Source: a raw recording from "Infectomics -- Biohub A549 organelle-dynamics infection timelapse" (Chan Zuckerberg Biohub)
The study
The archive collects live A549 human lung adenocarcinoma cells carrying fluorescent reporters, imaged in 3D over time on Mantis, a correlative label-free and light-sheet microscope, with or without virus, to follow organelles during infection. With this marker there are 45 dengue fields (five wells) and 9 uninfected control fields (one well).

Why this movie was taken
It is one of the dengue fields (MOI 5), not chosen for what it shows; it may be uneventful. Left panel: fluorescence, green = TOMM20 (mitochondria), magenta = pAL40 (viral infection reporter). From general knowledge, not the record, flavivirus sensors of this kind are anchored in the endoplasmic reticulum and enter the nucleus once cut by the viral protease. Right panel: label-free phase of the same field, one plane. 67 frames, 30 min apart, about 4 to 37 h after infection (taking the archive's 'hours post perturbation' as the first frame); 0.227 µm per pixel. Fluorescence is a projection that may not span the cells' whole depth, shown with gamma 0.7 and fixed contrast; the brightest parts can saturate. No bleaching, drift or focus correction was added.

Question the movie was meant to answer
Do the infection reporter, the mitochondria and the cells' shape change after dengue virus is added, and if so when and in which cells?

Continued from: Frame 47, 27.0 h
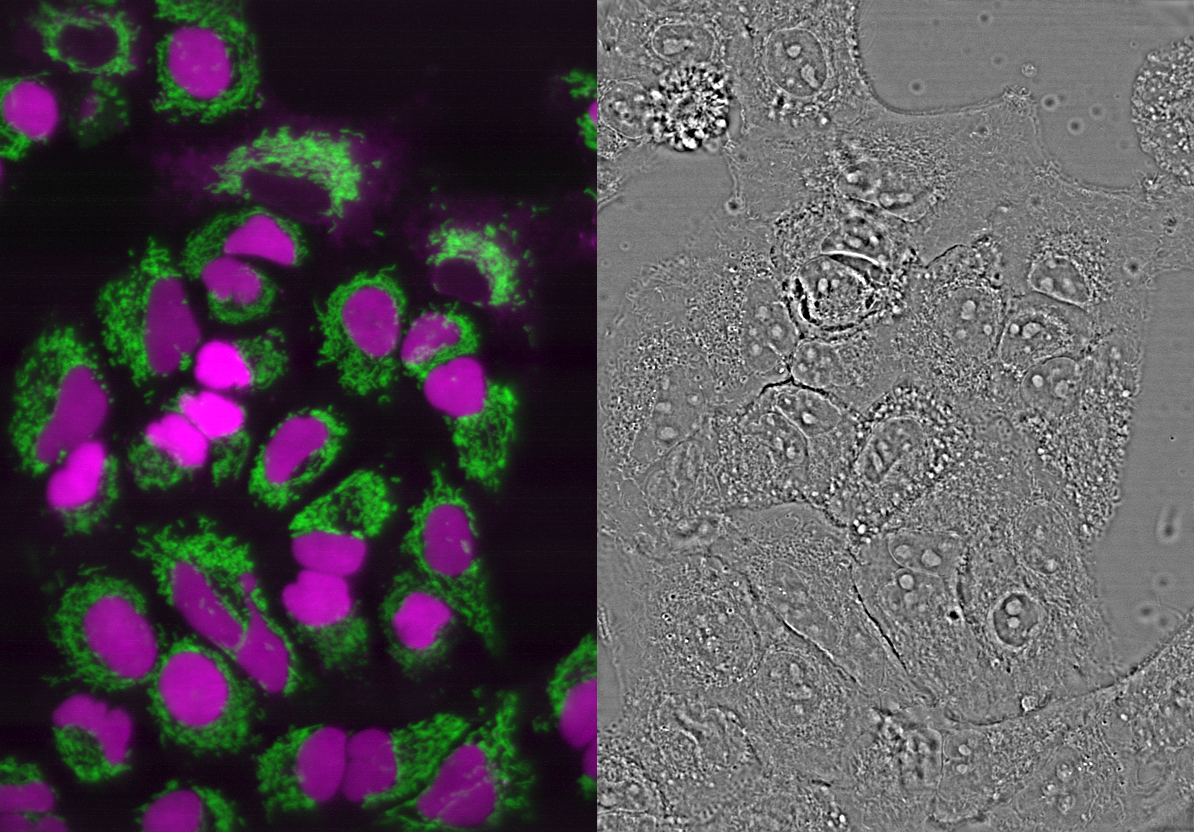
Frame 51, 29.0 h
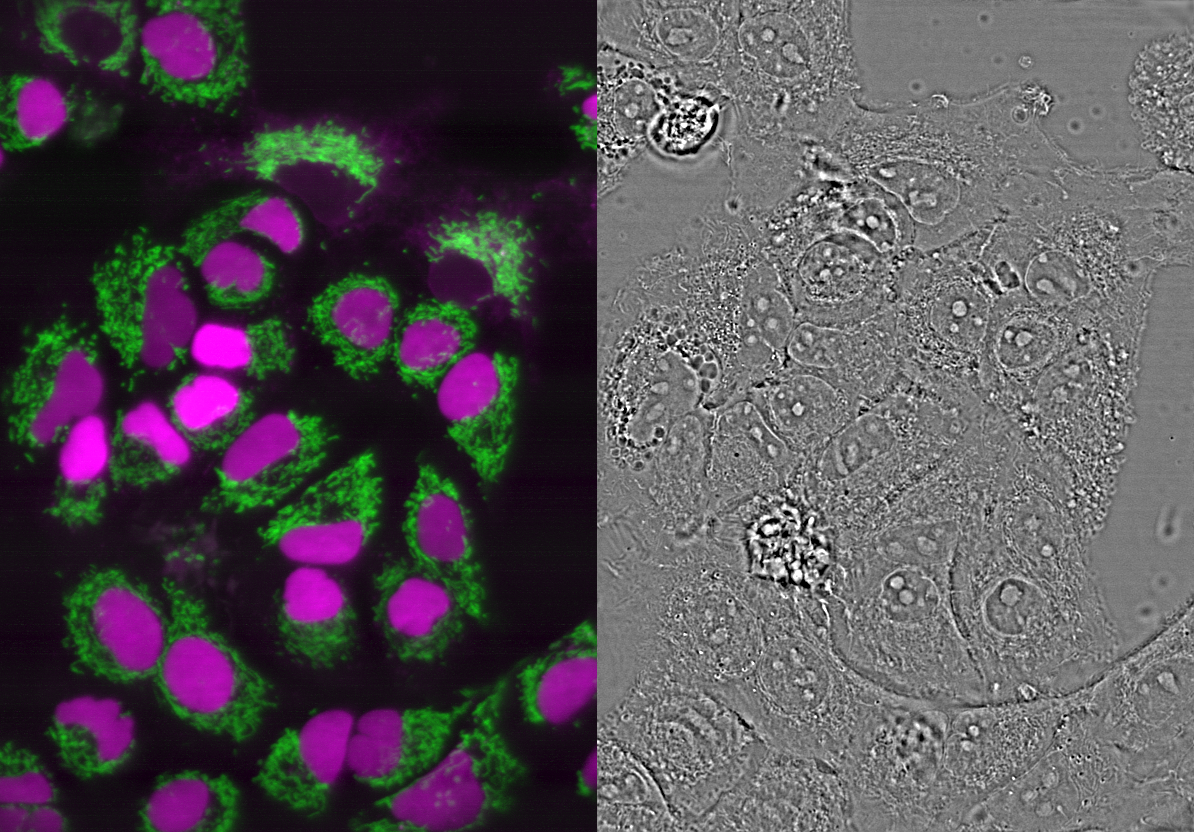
Two abutting nuclei below the bright cluster, those of the bent-nucleus cell's daughters, are lost as their cytoplasm collapses in a fourth death event. At 27.5 h TOMM20 is threadlike around them and pAL40 fills both, although one nucleus has a bulb on a thin neck, as a nucleus that formed around a lagging chromosome might. By 28.0 h there is one blebbing heap with a small pAL40-positive remnant; at 28.5 h pAL40 is diffuse, and by 29.0 h both markers are almost gone. The speed and blebbing fit apoptosis. A single heap suggests the nuclei shared one cell, perhaps after failed cytokinesis or fusion; two cells dying together remains possible.

Its pAL40 was only moderate, while the four brightest cells survive, move apart and keep mitochondria beside their nuclei. Reporter intensity therefore still does not predict death here.

The upper-central cell's clear crescents mostly close, while similar pockets ring the left-edge cell from 28.0 h. The upper pair's nuclei stay dim.

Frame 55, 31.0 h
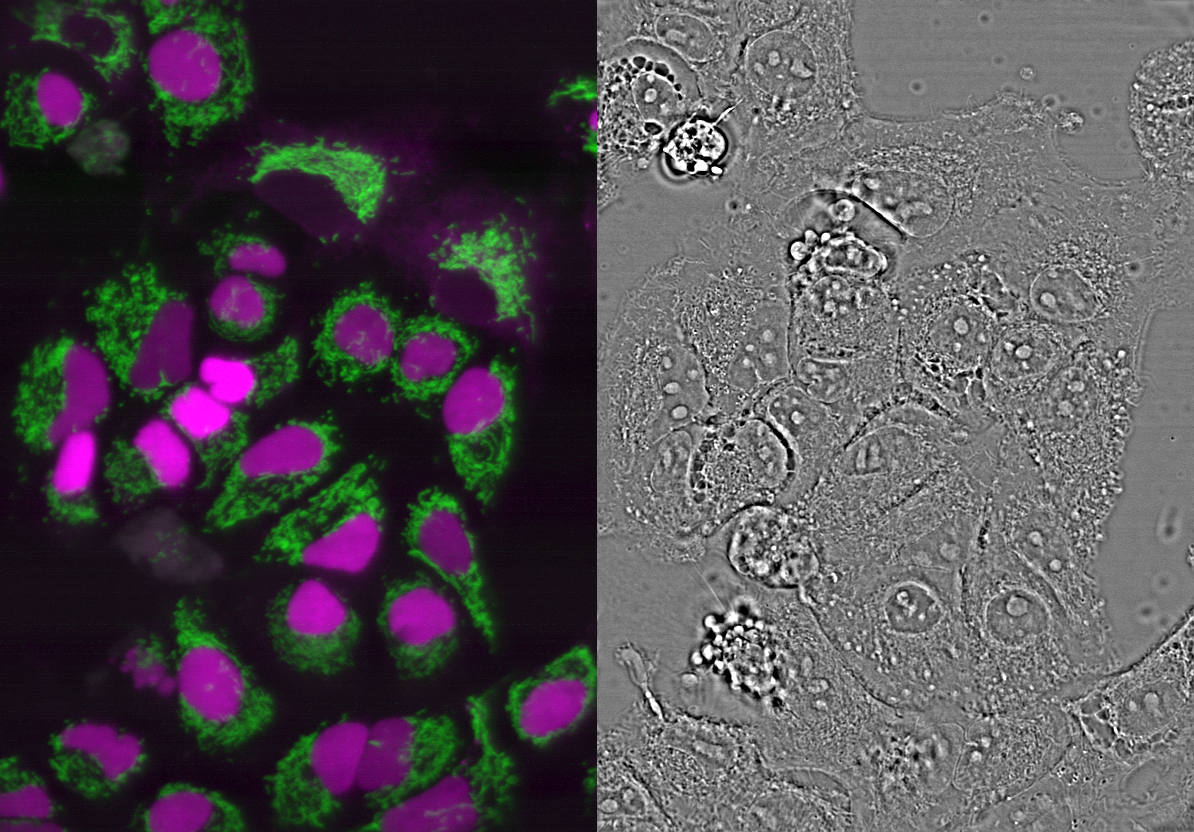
A fifth cell dies, and a sixth may be starting. The left of two touching cells below the last heap of debris is still spread at 30.5 h, with a full pAL40-positive nucleus and threadlike mitochondria. By 31.0 h it is a blebbing heap with mottled pAL40 remnants, while its neighbour stays intact. The speed again fits apoptosis, with adhesion loss and actomyosin blebbing. The upper of the two small upper-central cells also abruptly shrinks by 31.0 h: its nucleus flattens, its TOMM20 network thins and blebs surround it, though recovery remains possible.

Both had moderate pAL40, whereas the four brightest cells survive, so reporter intensity still does not predict death. The fourth cell's heap becomes a rounder, smoother body with faint haze in both channels, perhaps swelling after its membrane became leaky.

The left-edge cell's clear pockets close by 30.0 h, while others ring a bright-cluster cell whose mitochondria stay threadlike. The upper pair's nuclei remain dim.

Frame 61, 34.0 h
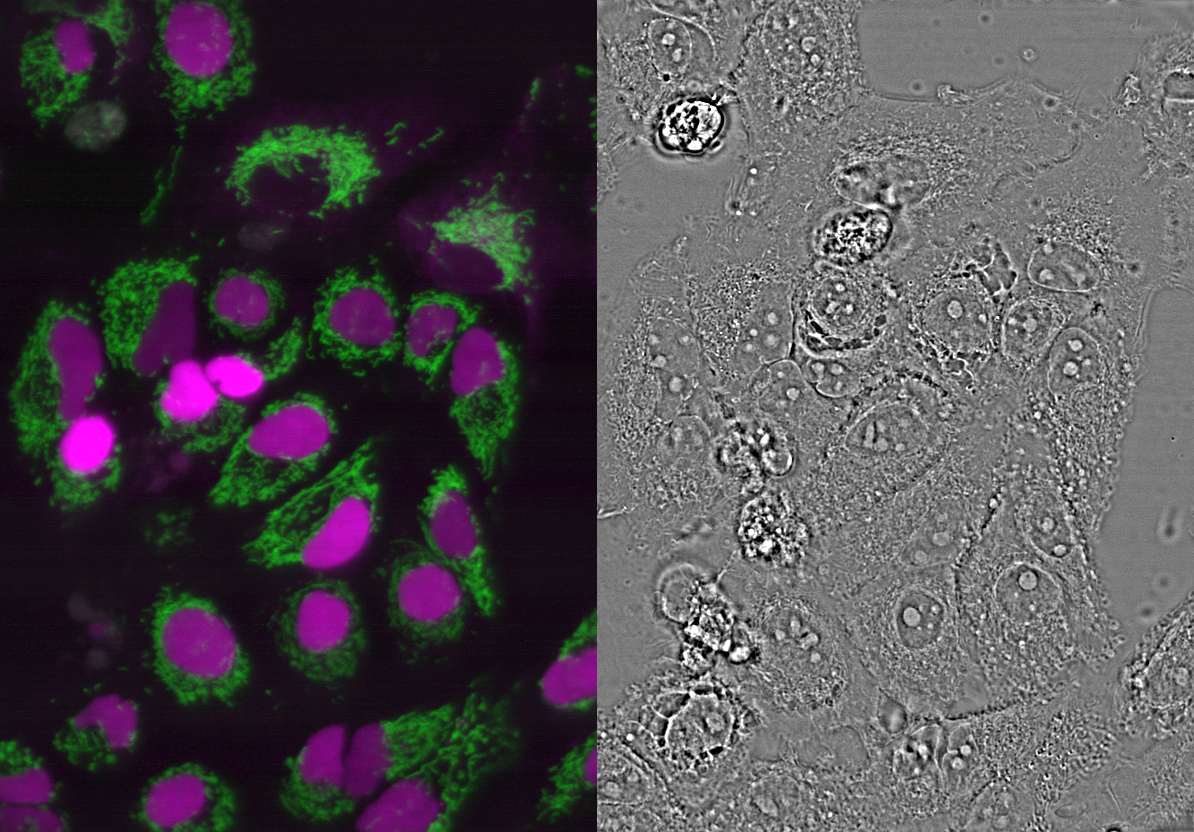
One of the four brightest cells now dies, ending the pattern in which that group survived. It is the candidate-lineage cell already ringed by clear pockets: at 32.0 h its nucleus is still nearly full of pAL40 and its TOMM20 still forms threads. By 32.5 h it has collapsed into a blebbing heap with faint fragments of both markers, and these nearly vanish by 34.0 h. The fast collapse fits apoptosis, and the pockets were probably early loss of adhesion here, although similar ones elsewhere closed. With several moderate cells already dead and three sisters or cousins still attached and very bright, this one death does not tie reporter level to killing.

Nuclear pAL40 is meanwhile fading in several living cells: in the right-flank cell and both right inner cells it is about half its 25 h level or less by 34.0 h, while the three brightest and one central daughter hold theirs. The unevenness argues against bleaching alone; reporter turnover outpacing synthesis in strained cells is one guess.

The small upper-central cell does not recover, confirming a sixth death: its markers drop sharply by 31.5 h and its heap condenses by 33.0 h. Its lower neighbour survives with a rounder nucleus. Pockets also open around a bottom-left cell with an irregular nucleus, which remains attached.

The upper pair's nuclei stay dim, with threadlike mitochondria.

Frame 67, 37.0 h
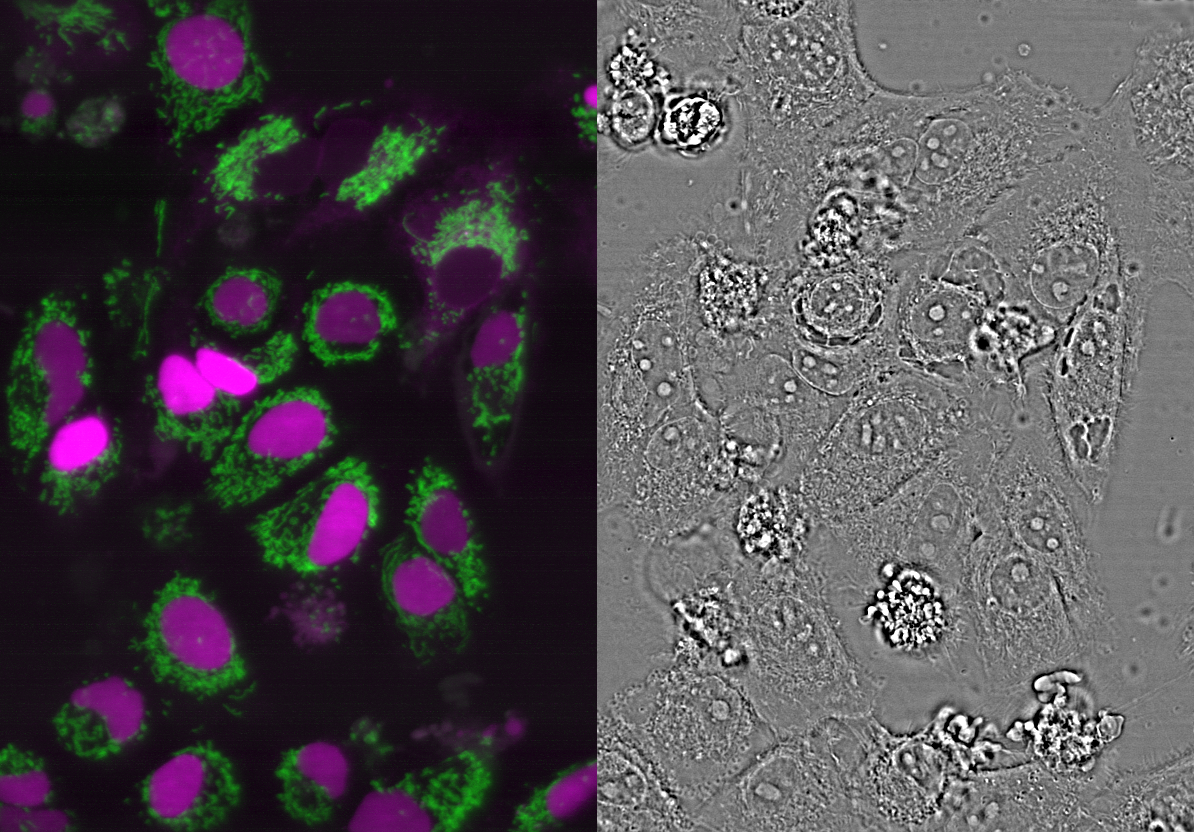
Cell death accelerates sharply: at least five cells collapse in three hours, against seven before. The granular left-flank cell becomes a blebbing heap by 34.5 h, a small right inner cell by 35.0 h, the upper-left corner cell and a lower-central cell by 36.0 h, and at least one lower-edge cell by 36.5 h. In the two inner cells, TOMM20 goes from threads to sparse dots as the body rounds, so fragmentation accompanies death. In two uninfected fields imaged the same way, one of them more crowded, cells leave no such lasting heaps, so crowding or imaging stress alone is a poor explanation and a late dengue effect is likely. The three brightest sisters and cousins survive, while the right-flank cell, its nuclear pAL40 still fading, narrows and clear pockets open around it, perhaps an early stage.

The left of the dim upper pair divides: two lobes share a thin bridge at 35.5 h, and both daughters flatten with rebuilt networks by 36.0 h. Their nuclei stay dim, so envelope breakdown alone does not load pAL40 into nuclei. This fits an uncleaved, membrane-anchored sensor, and makes these cells the best candidates for low or absent protease activity.

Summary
A549 cells form a crawling, dividing epithelial sheet, with mitochondria that reshape around the nucleus. Dengue replicates on ER membranes; if pAL40 is a typical sensor, viral protease releases it into the nucleus. At 4 h most nuclei excluded pAL40, apart from two. From about 8.5 h nuclear signal rose, and by 11.5–18 h it filled most nuclei; a published sensor of this kind also enters nuclei from about 8 h, and not in mock-infected cells (PMC9640912). Two cells stood out, brightening without dividing by about 10 h and 14 h. Both divided at 22–24.5 h: pAL40 dispersed through the rounded cells, then refilled the daughter nuclei within about an hour, as a soluble nuclear reporter would. TOMM20 networks broke into short pieces in mitosis and rebuilt afterward. Deaths, probably apoptotic, began at 16.5 h; seven occurred by 34 h and at least five more by 37 h, leaving gaps and debris. After about 25 h nuclear pAL40 faded in several living cells, though not in the brightest. Most surviving cells kept threadlike mitochondria. One upper pair, already divided by 7 h, stayed dim in its nuclei, and so did its later daughters; a cell at the top edge was also dim from about 17.5 h until at least 30 h.

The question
Yes for the reporter, probably for survival, and not visibly for mitochondrial shape. Nuclear pAL40 rises in most cells, clearly between the 4.0, 11.5 and 18.0 h frames, earliest and strongest in the two candidate cells. In two uninfected fields nuclei stayed dark to 37 h although cells divided, and a dengue field from another well repeated the rise, so the rise depends on dengue exposure. Mitochondria do not collapse or fragment persistently in bright cells; fragmentation accompanies mitosis or death. TOMM20 dims about twofold, but it does so in uninfected cells too, so bleaching or reporter loss is enough to explain most of it. Shape changes include rounding, reversible pockets and blebbing deaths, with deaths concentrated at 34–37 h (37.0 h frame). The two uninfected fields left no lasting heaps of dead cells, and the second dengue field had several from about 24 h, so dengue is the likely driver. Which cell dies is not predicted by reporter level: deaths struck moderate cells and one very bright cell, while three of the brightest survived. The control fields share one well, and no independent viral stain was used, so infection of any single cell is inferred.

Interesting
The dim upper lineage kept pAL40 out of its nuclei through division at 35.5 h, retaining cytoplasmic haze. It may have escaped infection or restricted the virus; its visible haze makes a complete lack of sensor unlikely. Dim clusters also occur in the second dengue field. The exclusion is clear, its cause uncertain; staining for NS3, double-stranded RNA and total sensor would separate these.

The brightest cells divided, and their four daughters were again very bright. Because uninfected nuclei stay dark even after division, infection that tolerates mitosis is the better reading. I am confident of the divisions, less so of infection in each cell. Lineage tracking with an uncleavable sensor, a protease inhibitor and endpoint viral RNA staining could decide.

Clear pockets ringed several cells; some closed, while one very bright cell died by 32.5 h. They could be junctional gaps from weakening adhesion or vacuoles, sometimes preceding death. Their reversibility is well supported, their identity is not. E-cadherin and membrane labels with a caspase reporter would test this.

